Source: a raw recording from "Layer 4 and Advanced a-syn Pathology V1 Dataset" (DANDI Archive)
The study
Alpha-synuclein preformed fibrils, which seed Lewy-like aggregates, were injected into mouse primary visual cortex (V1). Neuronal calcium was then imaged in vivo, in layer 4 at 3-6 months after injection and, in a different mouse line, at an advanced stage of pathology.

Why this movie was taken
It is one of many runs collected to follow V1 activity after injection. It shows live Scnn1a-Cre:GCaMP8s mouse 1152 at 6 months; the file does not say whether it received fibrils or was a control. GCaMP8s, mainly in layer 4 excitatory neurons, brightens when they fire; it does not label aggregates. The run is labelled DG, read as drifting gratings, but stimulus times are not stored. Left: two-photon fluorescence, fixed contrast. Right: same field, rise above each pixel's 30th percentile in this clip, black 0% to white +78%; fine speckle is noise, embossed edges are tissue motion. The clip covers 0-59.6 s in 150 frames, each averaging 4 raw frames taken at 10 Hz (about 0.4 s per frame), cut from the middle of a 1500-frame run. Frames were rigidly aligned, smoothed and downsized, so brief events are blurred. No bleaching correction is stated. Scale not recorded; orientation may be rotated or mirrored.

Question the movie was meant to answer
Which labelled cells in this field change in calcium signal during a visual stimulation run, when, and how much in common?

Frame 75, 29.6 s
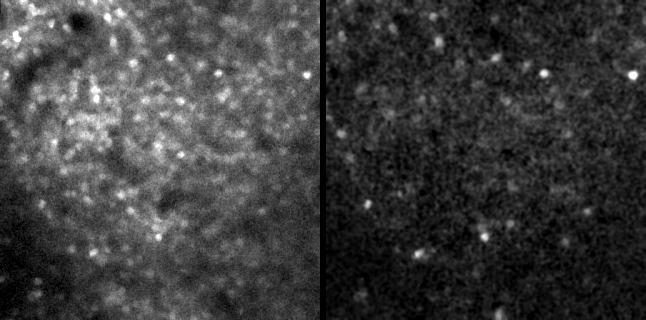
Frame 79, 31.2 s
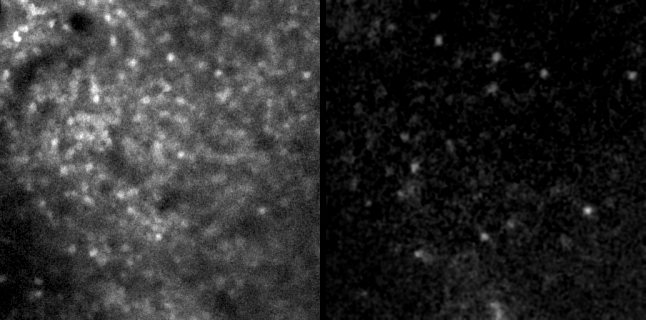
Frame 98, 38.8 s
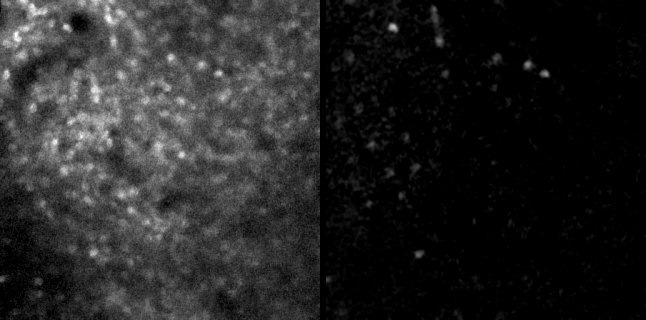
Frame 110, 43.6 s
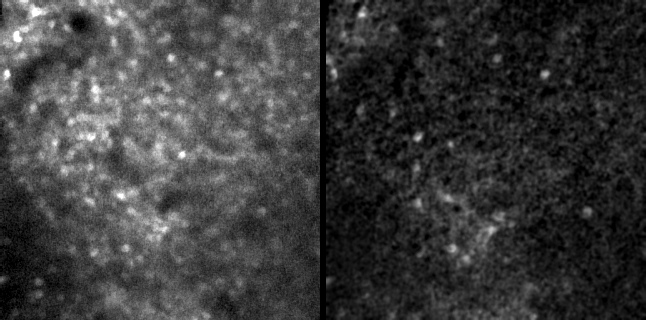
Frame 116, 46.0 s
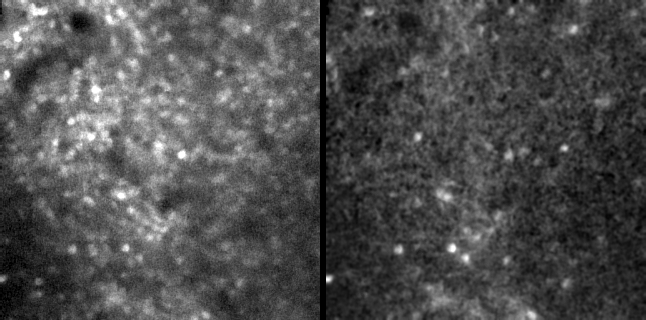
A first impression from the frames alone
One cell stays elevated for about 15 s, through both active periods and the field-wide lull. Seen in frames: a compact spot at one fixed place is raised at 28.8, 29.6, 30.4, 31.2, 32.0, 34.0, 35.6, 37.2, 38.8, 42.4, 43.6 and 44.0 s, and weakly at 40.8 s. The notes treat the 28.8 s responder and the later lull pair separately, but the position matches, so this is probably one elevation longer than the 9 s in the summary. Established knowledge: GCaMP8s decays in a few hundred milliseconds, so one burst cannot sustain it. Inference: it spans several cycles of the roughly 4 s neuropil rhythm and ignores the lull. Tonic firing, persistent drive, altered excitability or slow calcium clearance could produce it, as could slow focus drift onto the cell.

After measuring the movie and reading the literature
One neuron stays active for about 18 seconds
In a mouse visual cortex movie, one small cell stayed brighter than usual for about 18 seconds, most likely through repeated firing; two other cells in this movie and a few in two of five other movies did much the same, although a slow change of focus could not be ruled out.

What cannot be tested comes first: there is no z-stack, spike recording, stimulus timing, behaviour or treatment label, so the cause of this elevation is not established.

What is seen is solid. One compact spot at (218,73) stays above 0.3 dF/F from 27.6 to 46.4 s, against 0.01-0.07 outside, whatever ring weight is used. The two events that the first reader joined are one elevation, nearer 18 s than 15 s, with a ramp from about 21 s. At a stricter threshold it breaks into three pieces.

It is not smooth. Peaks at 29.6, 32.0, 36.0 and 41.6 s ride on it and fall about as fast as events in other active cells, which argues against slow calcium clearance. Simple decay from those peaks predicts 0.01-0.14 at 40.8 s, where 0.36 is seen, so activity continued between visible peaks; other troughs need no extra drive if decay is slow. Repeated firing is the likeliest account, but unbroken tonic firing is not shown. The cell does not simply ignore its surroundings: its slow level runs weakly against the field mean (r=-0.39), while its fast fluctuations follow it moderately (0.40, or 0.47 in the plateau).

Bursts and troughs share one centre and shape, so neighbours are not taking turns. Focus drift remains open. Slow structural components fit the trace with R2 0.68-0.76, and 31 cells brighten at its end. But 13% of shifted or reversed copies fit equally well, onset shows no excess of stepping cells, and the structure stays similar after the signal has fallen.

How unusual is it? It is the longest of 103 active cells here. Under a strict rule demanding riding bursts and no structural tracking, 3 of 103 qualify in this movie, and cells qualify in two of five others: 3 of 114 in the same mouse's spontaneous run at 3 months, and 2 of 96 in mouse 1001. None qualify in the other three, including this mouse's second 6-month run. So it is uncommon but not unique; a looser count of four in five movies includes plateaus that may be focus changes.

The record has no paper. The nearest opened result is slow, oppositely timed groups of neurons under gratings (PMC12021030), on cycles of about 6 s; slices show tens of seconds (PMC5766587). A fibril-seeded study found unchanged transient kinetics (PMC8643497). Nothing here points to pathology: this is probably a modest example of slow variation in one cell.

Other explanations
Slow focus drift as main cause: about 15%; a partial contribution is possible. For: structural components fit B with R2 0.68-0.76, 13% of shifted or reversed copies do as well, PC3 r about -0.68, and 31 ROIs rise at offset (46.4 s) against a usual 95th percentile of 31.6. Structure does change slowly throughout. Against: the fit is not beyond chance; steps at onset (14 up, 20 down of 341) are usual (13, 14); structure at 50-60 s resembles that in the plateau (0.974) while B is near floor; transients ride on it. The test does detect structure-tracking plateaus elsewhere (r 0.97-0.98), although with no z reference it cannot say that those are drift.
Slow calcium clearance: under 3%. Decay resembles other cells.
Several neighbours taking turns: under 5%. Stationary centroid and profile, one dominant pixel component, 59% then 8%.
Neuropil bleed-through: under 3%. Survives every ring weight.
Fibril-related altered excitability: about 3% as the underlying cause; overlaps with firing, untestable here.

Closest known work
Nearest: PMC12021030 (opened, passages). Mouse Neuropixels recordings including V1; spiking cascades with oppositely timed neuron groups persist during visual stimulation, gratings included. Same: slow, group-specific activity under stimulation. Differs: cascades last 5.6 +/- 1.6 s, not 18 s; spikes and arousal were measured. What is left as new is only one more example, longer, in a layer 4-targeted calcium movie.
PMC5766587 (opened, passages): isolated mouse somatosensory cortex; firing fluctuates from milliseconds to tens of seconds, with anti-correlated ensembles. Same: timescale, opposed groups. Differs: in vitro, no stimulus.
PMC8643497 (opened, passages): fibril-seeded mouse cortex; larger transients, unchanged kinetics; cites slower decay in a transgenic model. Differs: striatal seeding, 9 months, isolated transients, known groups; no such plateau in the passages read.
PMC10060165 (opened, passages): jGCaMP8 sensors, including V1 gratings; used for kinetics.
PMC7092962 (opened, passages): about 90% of mouse V1 layer 4 cells respond to gratings; no plateau in the passages read.
PMC7318612 (opened, passages): somata change relatively little with z displacements of a few microns; relevant to drift.

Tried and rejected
Corrections on rechecking: the first draft said cells in four of five other movies behaved alike and named (102,58) in the second 1152 run as the closest match. Withdrawn: under the strict rule only 2 of 5 qualify, and (102,58) no longer reaches 15 s, correlates -0.80 with local structural PC1, and had 44 ROIs rising at its onset (usual 95th percentile 44). 'Drive throughout' is narrowed to the trough tests in a check.
Rejected: slow clearance, lateral motion, neighbours taking turns, duplicate frames. Not excluded: focus drift. A local PC1 correlation of -0.76 came from patches that included active cells; with those masked, PC1 gave 0.46-0.52 and PC3 -0.66 to -0.69.
Processing: averaging 4 raw frames (0.4 s) blurs bursts but cannot bridge troughs seconds long. The whole run lies inside the 60 s clip, so excerpting did not cut it; the 30th-percentile baseline affects only the right panel, and the left-panel trace agrees. Single-plane imaging leaves focus open, and smoothing and downsizing leave light from above or below possible.
One script failed and was rerun. Folding at 4 s spans few cycles and proves no stimulus locking.

